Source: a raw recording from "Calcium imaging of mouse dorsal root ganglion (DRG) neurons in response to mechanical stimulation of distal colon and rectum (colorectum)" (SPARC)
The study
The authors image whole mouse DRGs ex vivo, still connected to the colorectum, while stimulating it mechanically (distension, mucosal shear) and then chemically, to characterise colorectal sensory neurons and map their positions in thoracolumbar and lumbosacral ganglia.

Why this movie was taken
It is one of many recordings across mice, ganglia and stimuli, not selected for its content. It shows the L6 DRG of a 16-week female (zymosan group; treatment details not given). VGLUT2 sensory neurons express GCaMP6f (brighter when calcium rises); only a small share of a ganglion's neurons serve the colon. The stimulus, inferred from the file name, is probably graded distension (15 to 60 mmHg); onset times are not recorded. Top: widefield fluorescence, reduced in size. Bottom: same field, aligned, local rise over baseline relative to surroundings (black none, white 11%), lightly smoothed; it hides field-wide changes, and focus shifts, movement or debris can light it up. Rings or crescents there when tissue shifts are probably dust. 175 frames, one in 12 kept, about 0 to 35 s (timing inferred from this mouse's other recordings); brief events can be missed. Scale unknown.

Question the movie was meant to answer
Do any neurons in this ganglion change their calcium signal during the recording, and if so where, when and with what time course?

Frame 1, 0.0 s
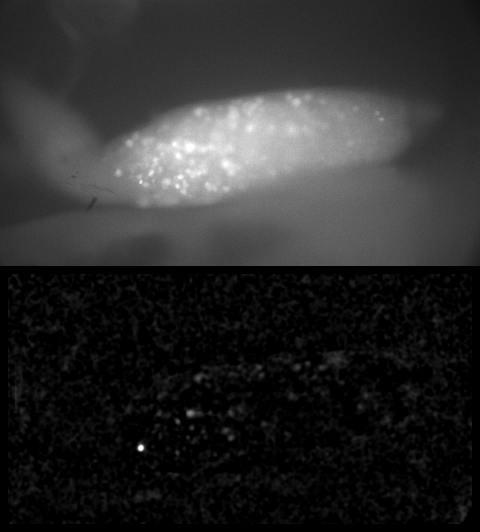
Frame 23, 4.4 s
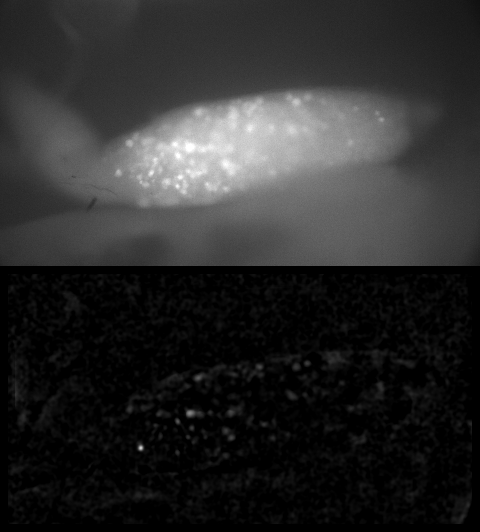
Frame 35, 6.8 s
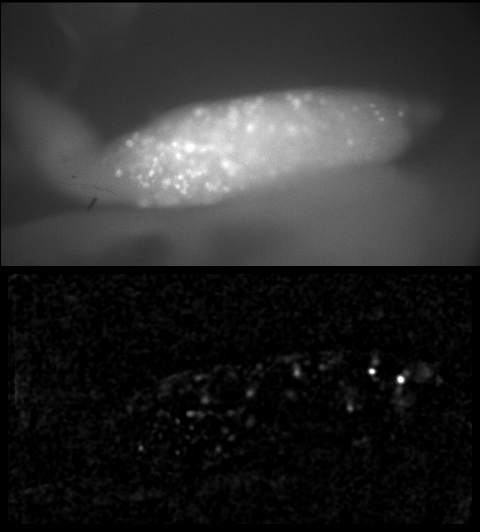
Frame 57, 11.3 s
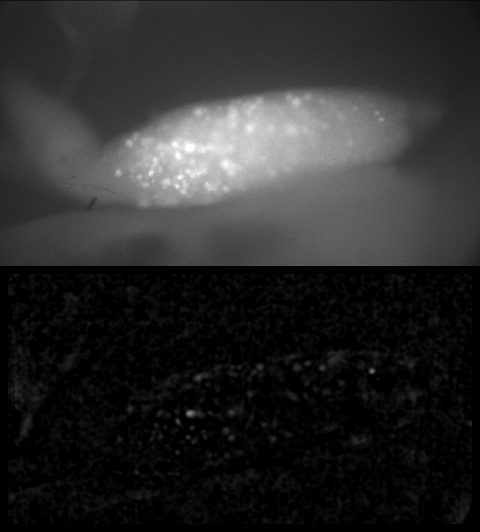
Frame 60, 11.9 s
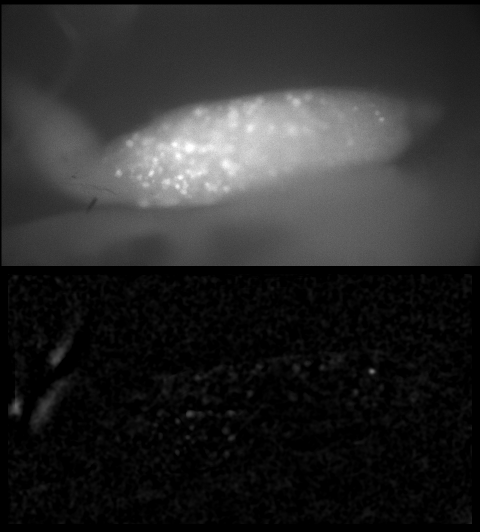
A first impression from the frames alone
One neuron follows its own slow calcium schedule, out of phase with the pull-locked responders. The frames show it raised at 0 s, fading over about 8 s, reappearing from about 27.5 s (some 3 s into the largest pull), still rising until about 32 s while all other responders unload after 29.8 s, and still well raised at 35 s. It stays in place through the large tissue return at 29.8 s, so displacement does not explain it. Both decays are much slower than those of the pull-locked cells. The early fall (about 23, 19 and 11% at 0, 2 and 4.4 s by the notes) steepens after 2 s, which simple clearance of one load would not do. Inference: spontaneous or tapering firing, drive from another organ, an after-response outlasting the largest stretch, or slow store release or poor clearance. A delayed response to the largest pull remains possible because only one onset was seen.

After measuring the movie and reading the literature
One tiny spot brightens slowly, ignoring most stretches
In a mouse sensory ganglion imaged while the colon was probably being stretched, one very small spot was bright at the start, faded over about nine seconds, stayed dark through two stretches and lit up again late in the last one; it stayed dark in three other recordings of the same ganglion, so spontaneous activity is the likeliest, but untested, cause.

Nothing in the data tests the cause: there are no spikes, no nerve block, no stimulus log and no long unstimulated record. What can be tested is whether the signal is real and whether it follows the stretches.

Sensory neurons of the L6 ganglion were filmed while the colorectum was, by the file name, distended in steps. The ganglion moves in four steps of increasing size, and responders at the far end light up with them. One spot near the nerve end does not. It is 30% above its surroundings in the first frame, falls to a tenth of that by 8.6 s without changing pace at step 1, and is silent through steps 2 and 3. It rises again from 27.6 s, about 2.9 s into step 4, peaks near 32 s and is still +22% at 35 s. Both events sit at the same tissue point with the same shape, despite a 21 px excursion, and static neighbours do not follow. The top-panel pixels show it directly, so the processed panel did not create it. Refocus does explain most of the jump at 29.8 s.

The count is small: two events, both cut by the ends of the movie, in 1 of 4 recordings of this ganglion. In the other three the site varies by 2.2-3.4%, where even a strongly blurred copy of the event would add 13%. One of these has the same four steps, which argues against a fixed delayed response to the largest stretch; a history-dependent one remains possible. A 10% change beside the site in that recording follows focus. A steady 5% offset in Lyr2_3s is unexplained.

Some findings weaken the first reading. The second decay was filmed for only 3 s. The clearest distension responders fade faster (0.4-1.6 s to half, against 4.2 s), but two weak spots took over 2.8 s after one step. A second cell is active before the stimulus in one recording, but rises near step 2 in another. The spot is narrower than all 25 static profiles fitted, so calling it a soma is an inference. 'Own schedule' is too strong.

Single-spike transients last 1.31 s here, so repeated firing or prolonged calcium elevation is needed. Spontaneous calcium transients in DRG neurons, increased by inflammation, are already published (PMC11017743); I found no report of this cell in the parts of the source paper read. I judge spontaneous activity of one small neuron likeliest, at about 55%: a real signal, and a single new example of a known phenomenon.

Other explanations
1. Delayed or after-response to the largest stretch, with the 0 s signal left from an earlier trial. About 20%. For: onset follows step 4, and the two decays match (68% and 63% left after 3 s). Against: absent in Lyr1_2d with the same four steps. That is one comparison of recordings; a history-dependent response is not excluded, and recording order is unknown.
2. A process, small non-neuronal cell or subcellular source (axon bleb, ectopic reporter, store release). About 20%. For: narrower than all 25 fitted static profiles and two responders, slow, at ring level when quiet. Against: the VGLUT2-Cre reporter should mark neurons; scale unknown.
3. Focus, movement, debris, saturation. About 5%. Against: fixed position and shape, neighbours do not follow, no clipping in the top panel.
Drive from another organ is a form of the best explanation, not separable here. The steepening first decay does not exclude simple clearance: a nearly saturated indicator turns an exponential into a sigmoid (established knowledge).

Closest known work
Nearest opened: PMC11017743 (passages): in vivo GCaMP6s shows spontaneous calcium transients in L4 DRG neurons, about 10% of neurons in controls and 32% after CFA, tested with lidocaine on the nerve; it notes some may arise in the soma. Same: activity without stimulus. Differs: L4, GCaMP6s, hindpaw, minutes-long records. Left as new: only this instance, one very small spot with slow events in a colorectal preparation, with the cause untested.
PMC6513768 (opened in passages): related L6 VGLUT2-GCaMP6f preparation; somata usually return to baseline in 1-2 s; passages read concern evoked responders.
PMC7991386 (opened in passages): source methods; single-spike transient 1.31 s.
PMC7811974 (abstract opening only): rat colitis, spontaneous activity in L6/S1 C-nociceptors.
PMC11024818 (abstract opening only): satellite glial calcium activity in painful states; bears on rival 2.

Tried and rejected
- Drift or debris: fixed position and shape across a 21 px excursion.
- Focus: explains most of the 29.8 s step, not the events.
- Exponential first decay: sigmoid fits better (AIC 534 against 675), but the biological inference was not accepted.
- Processing: top-panel pixels give the same events, so the clipped, smoothed bottom panel did not create them. Keeping one frame in 12 could hide brief spikes within events, not make changes lasting seconds. Reduction in size could blur a smaller source. The 35 s excerpt cuts both events, so duration and interval are lower limits.
- Onset hidden by defocus: a quarter of the event at blur sigma 2 px would still add about 3%, so lateness after step 4 is probably real (inference).
- Fixed delayed response: not seen in Lyr1_2d.
- Automatic scan for other unlocked cells: many hits followed focus, so no count is claimed.

